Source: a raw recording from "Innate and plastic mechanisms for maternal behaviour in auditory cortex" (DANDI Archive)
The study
Isolated mouse pups emit ultrasonic distress calls, and virgin females can learn to retrieve them while co-housed with a mother and litter. The authors imaged calcium in excitatory or inhibitory auditory cortex neurons of female mice during pure tones, recorded pup calls and tempo-morphed calls, to ask how much call sensitivity is innate and how pup experience and oxytocin shape it.

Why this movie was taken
It is one of many recordings made to compare mice, cell types and sounds. It shows the right auditory cortex, in vivo, of a pup-experienced (co-housed) virgin C57BL/6 female. Two-photon imaging of a calcium indicator (not named) in excitatory neurons; a cell brightens as calcium rises with firing. Prototypical calls, with the most common interval between syllables, were played; the session label suggests calls 71b, j6a and 61f. Sound times are not stored. One grey panel, 3.9 frames/s, 59.14 s, cut from raw frames 356-589 of 1220, so time 0 is not the recording start. Running mean of 3 frames (0.8 s), slight smoothing, fixed contrast, gamma 0.7; no motion or bleaching correction. Scale not recorded; the view may be rotated or mirrored. The excerpt was not chosen for its content and may be uneventful.

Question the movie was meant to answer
Do excitatory neurons in this field change brightness while prototypical pup calls are played, and if so which ones, when and for how long?

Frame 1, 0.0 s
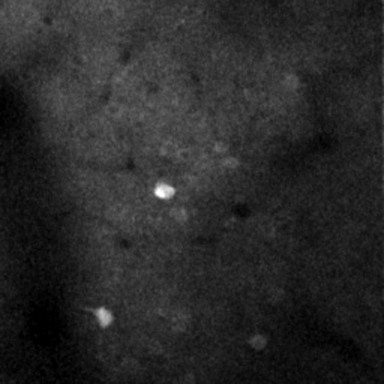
Excitatory neurons of the right auditory cortex, in a virgin female that has lived with pups, carry a calcium indicator here while pup calls are played. In auditory cortex generally, such cells receive sound-driven input from the thalamus and from one another, and local inhibition keeps their firing sparse. Each spike opens voltage-gated calcium channels, and the calcium clears over hundreds of milliseconds or more, so a burst should appear as a quick brightening with a slower fade. The test is whether calls with their usual syllable timing recruit particular cells.

At this moment most of the population looks quiet: only two cell bodies stand out strongly, one near the centre and one lower down with a thin process, probably a dendrite, leaving its soma. A few others are faintly visible, and dim, diffuse neuropil of unresolved dendrites and axons fills the space between. Small dark spots are probably blood vessels in cross-section, and the broad dark bands probably lie beneath surface vessels that block light. A single frame cannot separate firing from a high resting signal: the two bright cells may be active, or may hold excess indicator or be unhealthy, as indicator-filled, persistently bright cells often are. Only change over time can decide.

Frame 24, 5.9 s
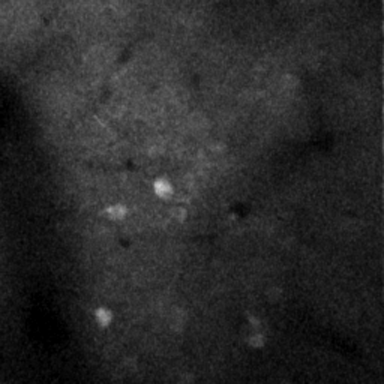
A neuron at the centre probably fired a burst between about 1.3 and 2 s: brightness there first fell by about a quarter, then nearly doubled while a thin dendrite toward its lower-left neighbourhood became visible. The dendrite is lost from view by 4.9 s and the soma is clearly dimmer by 5.9 s. Spikes travelling back into the dendrite would open calcium channels there, and a thin process clears calcium faster than a soma. This rise and slow fall weakens the idea that the cell is simply overfilled.

The outline also changes, from the wide oval at 0 s to a rounder soma displaced by about a quarter of its width. Since the surrounding anatomy hardly changes at the burst, two overlapping neurons may lie here, one fading as the other fires.

A second neuron, almost invisible at first, appears along that dendrite's path by 3.1 s, dips near 5 s and is bright again at 5.9 s, perhaps from repeated firing, though slight tissue movement accompanies both rises. The lower neuron's soma only dims slowly, so any response is sparse. Without sound times, no rise can be assigned to a call.

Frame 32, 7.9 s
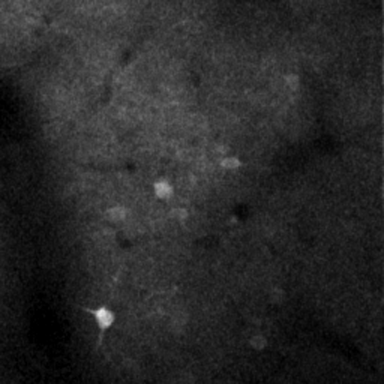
Different neurons now become active in turn, rather than the population firing together. A cell up and to the right of the central neuron, not visible at 6.1 s, appears by 6.7 s, peaks around 6.9-7.2 s and is fading by 7.9 s: a quick rise and slower fall, as expected from a short burst. Its ring shape means the indicator fills the cytoplasm but is kept out of the nucleus, generally a sign of a healthy cell.

The lower neuron follows, brightening sharply by 7.7 s and further at 7.9 s, with two processes showing beside its soma, so it is not simply overfilled, as I had allowed. Calcium is probably entering its dendrites as well, though a small depth shift may help expose them: a process near the faint cell at lower right disappears meanwhile. The neuron left of centre fades from about 6.1 s, as its calcium clears.

The staggered onsets argue against one shared volley, but cells could still prefer different syllables, or be firing spontaneously.

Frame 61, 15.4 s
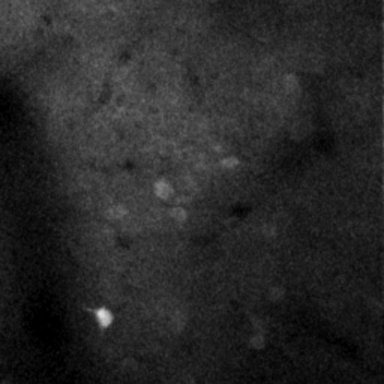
Excitatory neurons keep firing one or a few at a time, and some fire repeatedly. The lower neuron's calcium climbs to a peak by about 9.2 s, when a long, curved process, probably its dendrite, can be followed from near the soma toward the central cells. That process is lost by 10.5 s and the shorter ones then fade, while the soma is still bright at 15.4 s. Faster clearance from thin dendrites fits this, but so soon after 7.9 s the soma's persistence suggests further firing or a high resting signal.

A triangular neuron just above the central one, invisible at 7.9 s, is bright at 9.2 s and gone by 11.8 s. Its outline suggests a pyramidal cell, and its nearest neighbours barely change, which favours a brief burst over a depth shift. The neuron up and to the right of centre dims, brightens again at 10.5 s, then fades over about 5 s, so it is recruited twice. The central neuron slowly dims. A process at lower right, clearest near 12.8 s, could be either activity or movement.

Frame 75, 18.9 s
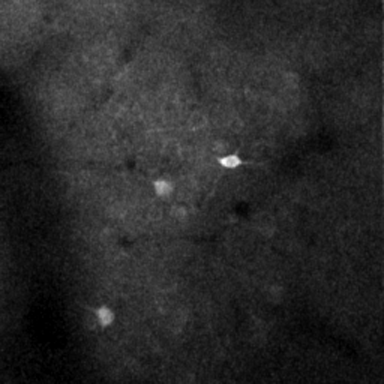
Two neurons are recruited one after the other while a third recovers. The round central soma, dim through 17.2 s, more than doubles in brightness by 17.9 s and is already fading at 18.9 s, as a brief burst would produce; its lower-left dendrite shows faintly near 17.7-17.9 s, as it did at 2 s. The neuron up and to its right, nearly faded after its second event, lights up by 18.4 s and is still brightening at 18.9 s, its third recruitment so far. Its dark nucleus is ringed by bright cytoplasm, and thin processes emerge beside the soma, one probably running down toward the central cells. Spikes are probably driving calcium into those dendrites as well.

The lower neuron dims gradually throughout, so calcium is probably clearing there after its earlier firing, and a field-wide brightness change cannot explain the two rises. The tissue does move at 17.7-18.4 s, by up to a tenth of a soma width, which may alter outlines but hardly accounts for so large a rise in the upper-right cell. Earlier, at 16.9 s, short fibres at the upper-left edge light up briefly while the surrounding anatomy stays in register, more like calcium in passing processes than refocusing. The close onsets could reflect successive syllables, shared input, arousal during the movement or chance.

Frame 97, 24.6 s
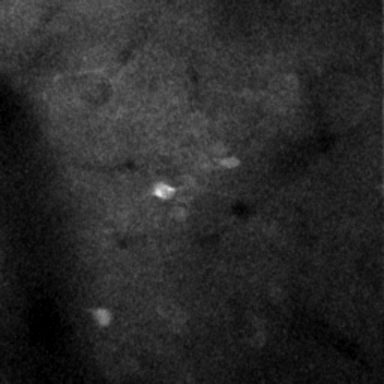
Activity passes back to the centre while the upper-right neuron recovers, but probably to a different central cell. The upper-right cell peaks at about 19.5 s, then dims to a faint soma by 24.6 s, its fine processes disappearing first. This resembles the slow fade after its second event, so calcium is probably being cleared with little new firing. The round central soma fades until 23.6 s. From 24.3 s the signal there rises sharply as a wide oval with a bright rim around a darker interior, displaced from the round soma and without the lower-left dendrite: the outline seen at 0 s. Probably a second neuron, overlapping the first in depth, has fired.

Some tissue movement accompanies the onset and may exaggerate it. A branching process also lights up at upper left, skirting a large dark, rounded profile, perhaps a vessel or unlabelled cell body, which then stands out. The neighbouring somata do not brighten with it, which still favours firing. A curved process beside the central cells, clearest at 23.6 s, precedes this rise, so it need not belong to either.

The lower neuron dims only slightly. Recruitment remains sparse, with no link to a particular call established.

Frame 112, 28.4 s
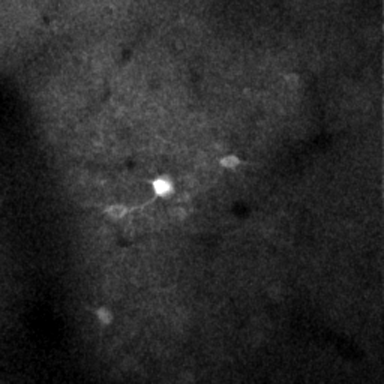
Both overlapping central cells probably fire in this interval, and neighbours rise with the second event. The oval soma peaks near 25.3 s and fades until 27.4 s, as calcium clears; it stays oval after the surrounding anatomy is back in register, which favours a separate cell over a shifted view of the round one. From 27.9 s the round soma brightens sharply, giving the strongest central signal so far, and its dendrite shows running to the neuron left of centre, which reappears with a dark nucleus. The cell up and to the right about doubles and shows a short process. Probably spikes have driven calcium into somata and dendrites together, through shared input or local excitation. The joined outlines do not prove a synapse.

This pairing resembles that at about 1-3 s, so it may be repeated co-recruitment. The tissue makes a brief, marked movement at 27.4-27.9 s, just before the rises, but has largely realigned by 28.4 s while they continue, so refocusing alone is unlikely; the movement may instead accompany a change in arousal. The faint cell just beneath the central pair and the lower neuron hardly change. This is the clearest near-synchronous event so far, a candidate call response that cannot be confirmed without sound times.

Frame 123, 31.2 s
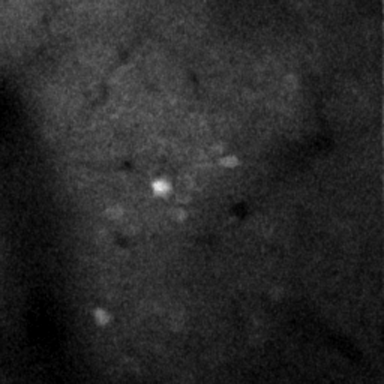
The co-recruited neurons are now recovering together, with no clear new burst. The left and upper-right cells brighten slightly further to about 28.9 s, then both fade. The left cell is a faint blur by 30.7 s, having lost half its signal in about 1.6 s, while the upper-right one halves in about 2 s and is still distinct at 31.2 s. The round central soma, brightest early on, falls to about half by the end. Calcium is probably being pumped out and buffered as firing stops, with the cells differing in how much they fired or how fast they clear it.

The dendrite between the central and left cells thins from 29.4 s and is lost by 30.7 s, while the central soma stays bright, again fitting faster clearance from a thin process. The surrounding anatomy stays in register from about 29 s, so a depth shift is not needed to explain the fade; the left cell's dark nucleus would also become hard to see as its cytoplasm dims. The lower neuron holds nearly steady, so bleaching or field-wide dimming is unlikely. The shared decline supports one brief event at about 28-29 s, but not its cause.

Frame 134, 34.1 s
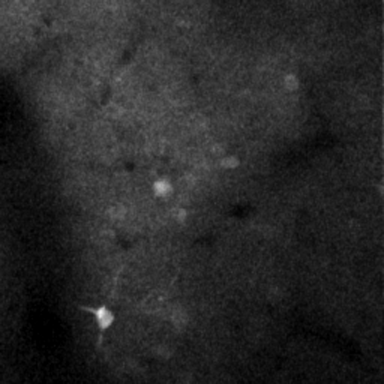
The lower neuron fires its second clear burst, about 25 s after its first. Its soma holds nearly steady until 33.0 s, then brightens by 33.5 s and further at 34.1 s, while one process to its side and another below it light up. A thin, curved process also emerges above the soma, resembling the one seen near 9 s, so spikes are probably driving calcium into the same dendrites again. The cells around the centre keep dimming, which rules out a field-wide brightening. A small depth shift may still help expose the processes, since a short one flickered beside the soma at 31.7 s without a rise in the soma.

Just before this, a neuron far to the upper right, barely visible until 31.7 s, brightens by 32.3 s as a ring around a dark nucleus, peaks near 32.8 s and then fades partly: probably a brief, weak burst. Firing therefore passes to distant cells one after the other, again without a known sound to tie it to.

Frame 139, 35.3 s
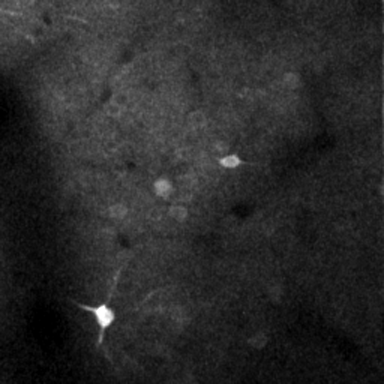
The lower neuron keeps firing, or is still accumulating calcium from its burst, while the cell up and to the right of the central neuron joins it, probably its fifth recruitment. The lower soma brightens through 35.3 s, and its upper process can now be followed almost to the cell body, which strengthens the view that this is its own dendrite. The upper-right cell rises only slightly at first, then sharply from 35.1 s, with bright cytoplasm around a darker nucleus and a fine process leaving its outer side, probably as spikes let calcium into soma and dendrite together.

The central neuron dims a little and the far upper-right cell fades, so the rise is selective. Short fibres at the upper-left edge light up from about 34.3 s, the same ones as at 16.9 s. A brief movement of the tissue near 34.8 s may help expose them, but they stay bright at 35.3 s when the surrounding anatomy is back in register, so calcium is probably rising in those processes, whose cell bodies are out of view. The two active cells' onsets are about 1 s or more apart, suggesting sequential recruitment rather than one volley; the driving sound remains unknown.

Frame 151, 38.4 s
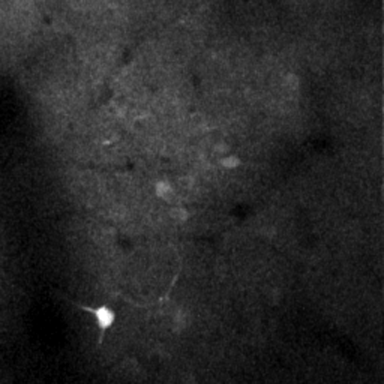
The cell up and to the right of the central neuron recovers from its burst, while the lower neuron keeps high somatic calcium. The upper-right cell peaks at about 35.8 s, then loses its fine outer process and halves in under 2 s, leaving a dim soma by 37.4 s. This is faster than the fades after its second and third events but like those after 7 s and 29 s, so pumping and buffering of calcium after a short burst could explain it; the longer fades probably included further firing.

The lower neuron's upper process dims from 35.8 s and is lost by about 37.4 s, though its soma hardly changes, as faster clearance from a thin branch predicts. Then a different thin, curved process with a small bead appears by 37.9 s, arching from near that soma toward the faint cell beneath the central one. It could be a dendrite or an axon branch, and its owner is uncertain. Short fragments of other processes light up at the same moment well above the central neuron. The surrounding anatomy stays in register, and the upper-left edge fibres do not return with them, so calcium entering these processes is more likely than a depth shift. No soma in view shows a clear new burst, so their cell bodies probably lie outside the plane.

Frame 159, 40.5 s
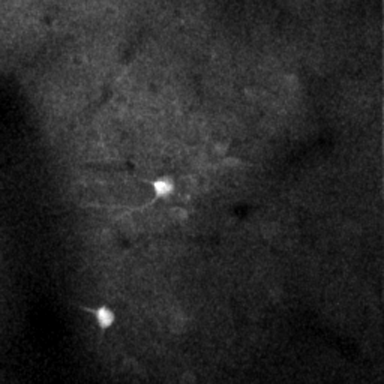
The round central neuron fires what is probably its fourth burst of this excerpt, if the oval event near 25 s belonged to an overlapping cell, and calcium rises in its dendrites with it. The soma stays dim through 39.4 s, then is more than three times brighter by 40.2 s, and holds at 40.5 s. A process leaves its underside, curves away toward the left and appears to fork, while a shorter one leaves its side. Because the curved process joins this soma while the neuron left of centre stays barely visible, it is probably the central cell's own dendrite, settling an ownership left open at 28.4 s. It also shows that the central cell can fire without clear recruitment of that neighbour.

The faint cell just beneath hardly changes and the surrounding anatomy stays in register, which favours firing over a depth shift. Other fine processes brighten nearby and may be further branches of the same cell.

The lower neuron dims slowly as calcium clears, and the beaded process is almost gone by 39.4 s. No call can be assigned to this burst.

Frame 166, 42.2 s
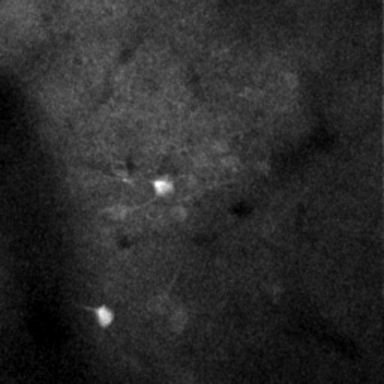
The central neuron is probably only beginning to recover from its burst: its soma dims slightly but is still bright at 42.2 s, with no clear new rise. Its curved dendrite weakens within half a second and is nearly lost by 41.5 s, which by itself would fit faster calcium clearance from a thin process. By 42.2 s, however, a process along much the same route is visible again without any brightening of the soma, so tissue moving in depth probably explains much of that loss and return. This weakens my earlier use of dendrite disappearance as evidence of rapid clearance.

Other fine processes emerge at 42.2 s on both sides of the central soma, and a faint one appears above the dim cells near the lower neuron from 41.5 s, also favouring a depth shift. The neuron left of centre returns as a dim blur from about 42.0 s; weak firing is possible, but refocusing is as likely. The lower neuron loses its downward process while its soma stays bright, so no new recruitment is secure.

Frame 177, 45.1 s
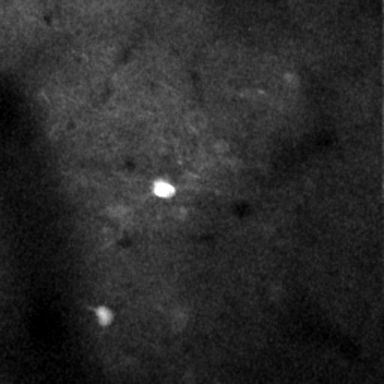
The oval neuron overlapping the round central one probably fires, while the round cell is still recovering from its last burst. Brightness there is nearly steady until 44.0 s; at 44.5 s a wide oval with a bright rim around a darker interior, probably its nucleus, emerges as it did near 24.5 s, and by 45.1 s the signal has more than doubled. The lower neuron dims meanwhile, so the rise is selective. The lower-left dendrite does not brighten clearly, unlike at 40.5 s, as expected if that branch belongs to the other cell. The surrounding anatomy is in register at 44.5 s, though the tissue moves again by 45.1 s.

Earlier, several structures light up together. The neuron left of centre rises about fourfold from 41.5 s to peak at 43.0 s, reaching four-fifths of its 28.9 s peak, and then fades over several seconds. A short, branching process just above it flashes even more strongly at about 42.8 s and is lost by 45.1 s, and a faint cell beyond the upper-right neuron also brightens. The tissue is displaced by about a tenth of a soma width at that time, so refocusing may contribute, but the strength and slow fade of the left cell favour firing, perhaps from shared input. The far upper-right cell becomes only slightly clearer.

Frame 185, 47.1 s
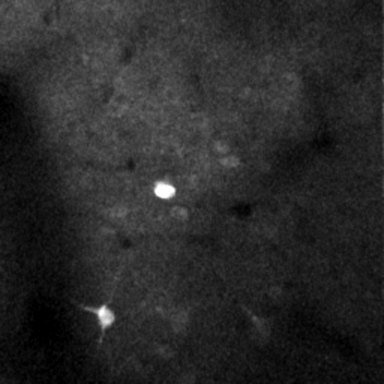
The lower neuron probably starts its third burst, about 13 s after its second began. Its soma stays dim through 46.3 s, then brightens by 46.9 s and further by 47.1 s, as its side process lengthens, another appears below and a faint upper one emerges, the same arrangement as near 34 s. This recurrence supports these being its own dendrites, filling with calcium as the cell fires.

The tissue moves near 45.3 s, before the rise, but the surrounding anatomy is back in register by 46.9 s, so a depth shift is unlikely to explain it. A process at lower right, last bright near 13 s and 20-21 s, lights up again from 46.3 s and may be active too. The cell up and to the right of centre roughly triples by 46.1 s and fades by 47.1 s. This is its sixth rise but a small one, and it follows the movement, so weak firing and refocusing remain open.

The oval central neuron stays near its peak for 2 s, suggesting sustained firing or slow clearance, though its soma is at the top of the display range, which could hide a small decline. No call can be assigned.

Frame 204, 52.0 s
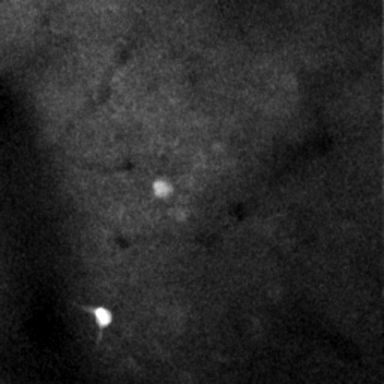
The central and lower neurons now move in opposite directions: calcium drains from the central cells while the lower one completes its rise. The lower soma peaks at about 48.7 s and falls by only about a sixth by 52.0 s, a little more slowly than after its earlier peaks. Slow clearance may be enough to explain this, with some extra firing possible; part of the soma also sits at the top of the display range. Its upper dendrite, clearest at 47.9-48.6 s, is lost by 49.7 s, whereas the side and downward processes fade gradually while remaining attached. With the surrounding anatomy in register throughout, that staggered loss fits faster clearance from thin branches. A separate short fibre nearby also appears at 47.9 s and vanishes.

The central signal halves between about 48 and 52 s, with only a small hump at 48.4 s, probably as pumps and buffers remove calcium after the oval cell's burst. The outline becomes rounder by 49 s, probably because the fading oval cell lets the round one beside it show again. The cell left of centre shows only a small, brief brightening, too weak to count as firing. The upper-right cells fade too, leaving no clear new recruitment.

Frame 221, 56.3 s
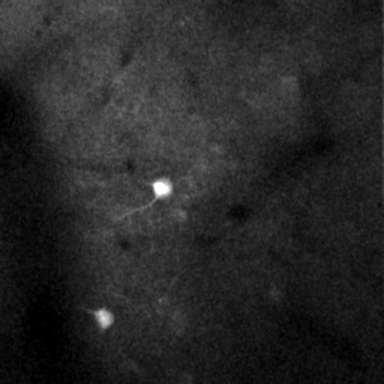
The round central neuron fires again as the lower neuron recovers. First comes a small event: the central soma, fading until 52.5 s, brightens by nearly half to about 53.3 s and then fades again to 55.3 s. A short fibre beside it shows as well, and a tissue movement near 52 s just precedes this rise, so it is only a possible weak burst. Then the soma brightens sharply from 55.8 s and has doubled by 56.3 s; the 0.8 s averaging blurs the true onset. Its lower-left dendrite lights up along the route seen near 40 s, joined to the soma, and a short process shows at its side. The neuron left of centre stays unseen, so this recurrence strengthens the view that the dendrite belongs to this cell, with back-travelling spikes probably bringing calcium into it.

The tissue moves around 56 s too, which may exaggerate the event, and a beaded fibre near the lower neuron, like that at 37.9 s, reappears. But the faint cell just beneath the central pair does not brighten, which favours firing.

The lower soma keeps dimming and its downward process is lost, so firing has probably slackened and calcium is being cleared. Opposite changes again argue against a shared volley; no call can be assigned.

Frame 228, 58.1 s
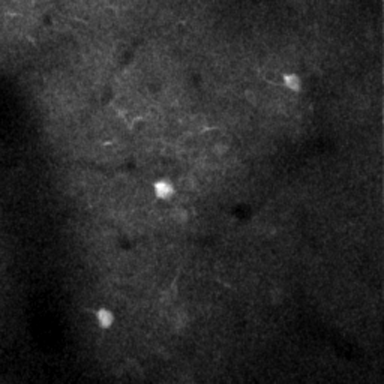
The far upper-right neuron becomes the newest candidate for firing, while the central neuron begins to recover. The far cell is only a faint blur until 57.3 s, emerges by 57.6 s and is about six times brighter by 58.1 s, when a thin, curved process, probably its dendrite, joins the soma. Spikes are probably bringing calcium into both. Short fibres light up from 57.6 s above the central neuron and at the upper-left edge, and a pale, ring-like cell emerges nearby. Some tissue movement accompanies this, but the fibres above the centre also lit up near 38 s without any brightening of the far cell, so a return to that plane does not explain its rise. Its filled, wedge-shaped outline differs from the ring seen near 32.8 s, so this could be another depth of that cell or an overlapping neighbour. Several processes and a soma brightening together may mean shared input.

The central cell's lower-left dendrite shortens by 56.8 s and is gone by 57.3 s, while its soma holds near its peak to 57.6 s, then falls by about a sixth by 58.1 s. Calcium may clear faster from the thin branch, but the soma's more angular outline could also mean the plane moved or the overlapping cell contributes. The lower neuron continues to dim slightly. No call can be assigned.

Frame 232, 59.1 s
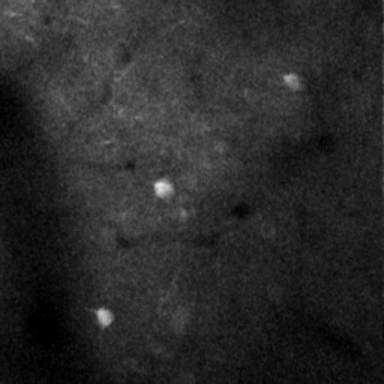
The far upper-right neuron's brightening has passed its peak: its soma is brightest at about 58.4 s, then dims by about a third by 59.1 s, and its thin process is lost by about 58.9 s. Calcium is probably clearing after a brief burst, faster from the thin process than from the soma. The tissue moves near 58.4 s and the fibres above the central neuron and the pale, ring-like cell fade over the same second, so some refocusing is possible. Yet the surrounding anatomy is back in register at 59.1 s while the soma remains several times above its resting level, which favours firing. The central neuron loses about a further quarter of its brightness, consistent with continued clearance, and the lower one barely changes. No cell starts a new burst.

Over this excerpt, a few excitatory neurons change brightness repeatedly, mostly in turn, with rises within about one to two seconds and falls over one to ten seconds. The signal at the centre probably comes from two overlapping cells. That fits sparse firing, with movement confounding some of the smaller changes. Whether pup calls drove any of it would need the sound times and repeated trials.

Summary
Excitatory auditory cortex neurons generally receive sound-driven input from thalamus and cortex, and firing is sparse: in awake rats, fewer than 5% are strongly driven at any instant [PMC2214813]. Spikes admit calcium, which pumps and buffers then clear. Here most of the population stays dim, while a few cells brighten within one or two seconds and fade over one to ten.

The central signal probably comes from two overlapping neurons. A round one with a lower-left dendrite rises near 2, 17.7, 28, 40 and 56 s, perhaps weakly near 53 s; an oval one is bright at 0 s and rises near 24.5 and 44.5 s. The lower neuron rises near 7.7, 33.5 and 47 s, each time with its dendrites. The cell up and to the right of centre rises near 7, 10.5, 18.4, 28.5 and 35 s, weakly near 46 s; the cell left of centre near 3, 6, 28.5 and 42.5 s. A triangular cell brightens near 9 s, and a far upper-right one near 32 and 58 s. Cells mostly take turns, but some rise together near 28.4, 42.5 and 58 s.

The tissue also moves, by up to about a tenth of a soma width, which may distort smaller changes. Thin processes often light up while the surrounding anatomy stays in register, so many are probably active dendrites or axons rather than refocused ones.

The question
Partly. Some excitatory neurons clearly change brightness, but the movie cannot show that calls caused it. The strongest case is the lower neuron, which brightens about sixfold between 32.5 and 35.8 s with several processes, halves over roughly 7-8 s, and rises again by 47.1 s. The central cells are dim at 35.3 s but very bright at 47.1 s, whereas the cell up and to the right is bright at 35.3 s and faint at 47.1 s. These opposing changes rule out a field-wide brightness change. Events last one second to more than ten. Rises show no securely regular recurrence that would betray a repeated sound, and cells in another field of this mouse also brighten at scattered times during pure tones. Without sound times, repeats or a silent baseline, call responses and spontaneous firing cannot be separated.

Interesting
1. The two central cells take turns at one spot. Their somata are displaced by about a quarter of a soma width, their time courses are unrelated, and the dendrite brightens clearly only with the round one, even though the surroundings are in register for much of both states. Fairly confident; a fine depth stack would settle it.

2. The upper-right cell's rises tend to coincide with small tissue movements. Elsewhere, brief whisker twitches and small body movements engage some auditory cortex neurons, and sounds can trigger them too [PMC13326863]. It could therefore follow arousal, sound-evoked movement or a focus change. Low to moderate confidence; video of the face and body, plus a calcium-insensitive reference dye, would separate these.

3. The upper-right cell looks spindle-shaped with a process at its outer end, but at 18.9-19.5 s other processes leave its top and underside. It is probably a pyramidal cell cut obliquely or, less likely, an interneuron labelled off target. Low confidence; tracing it in a depth stack and staining for GABA would decide.

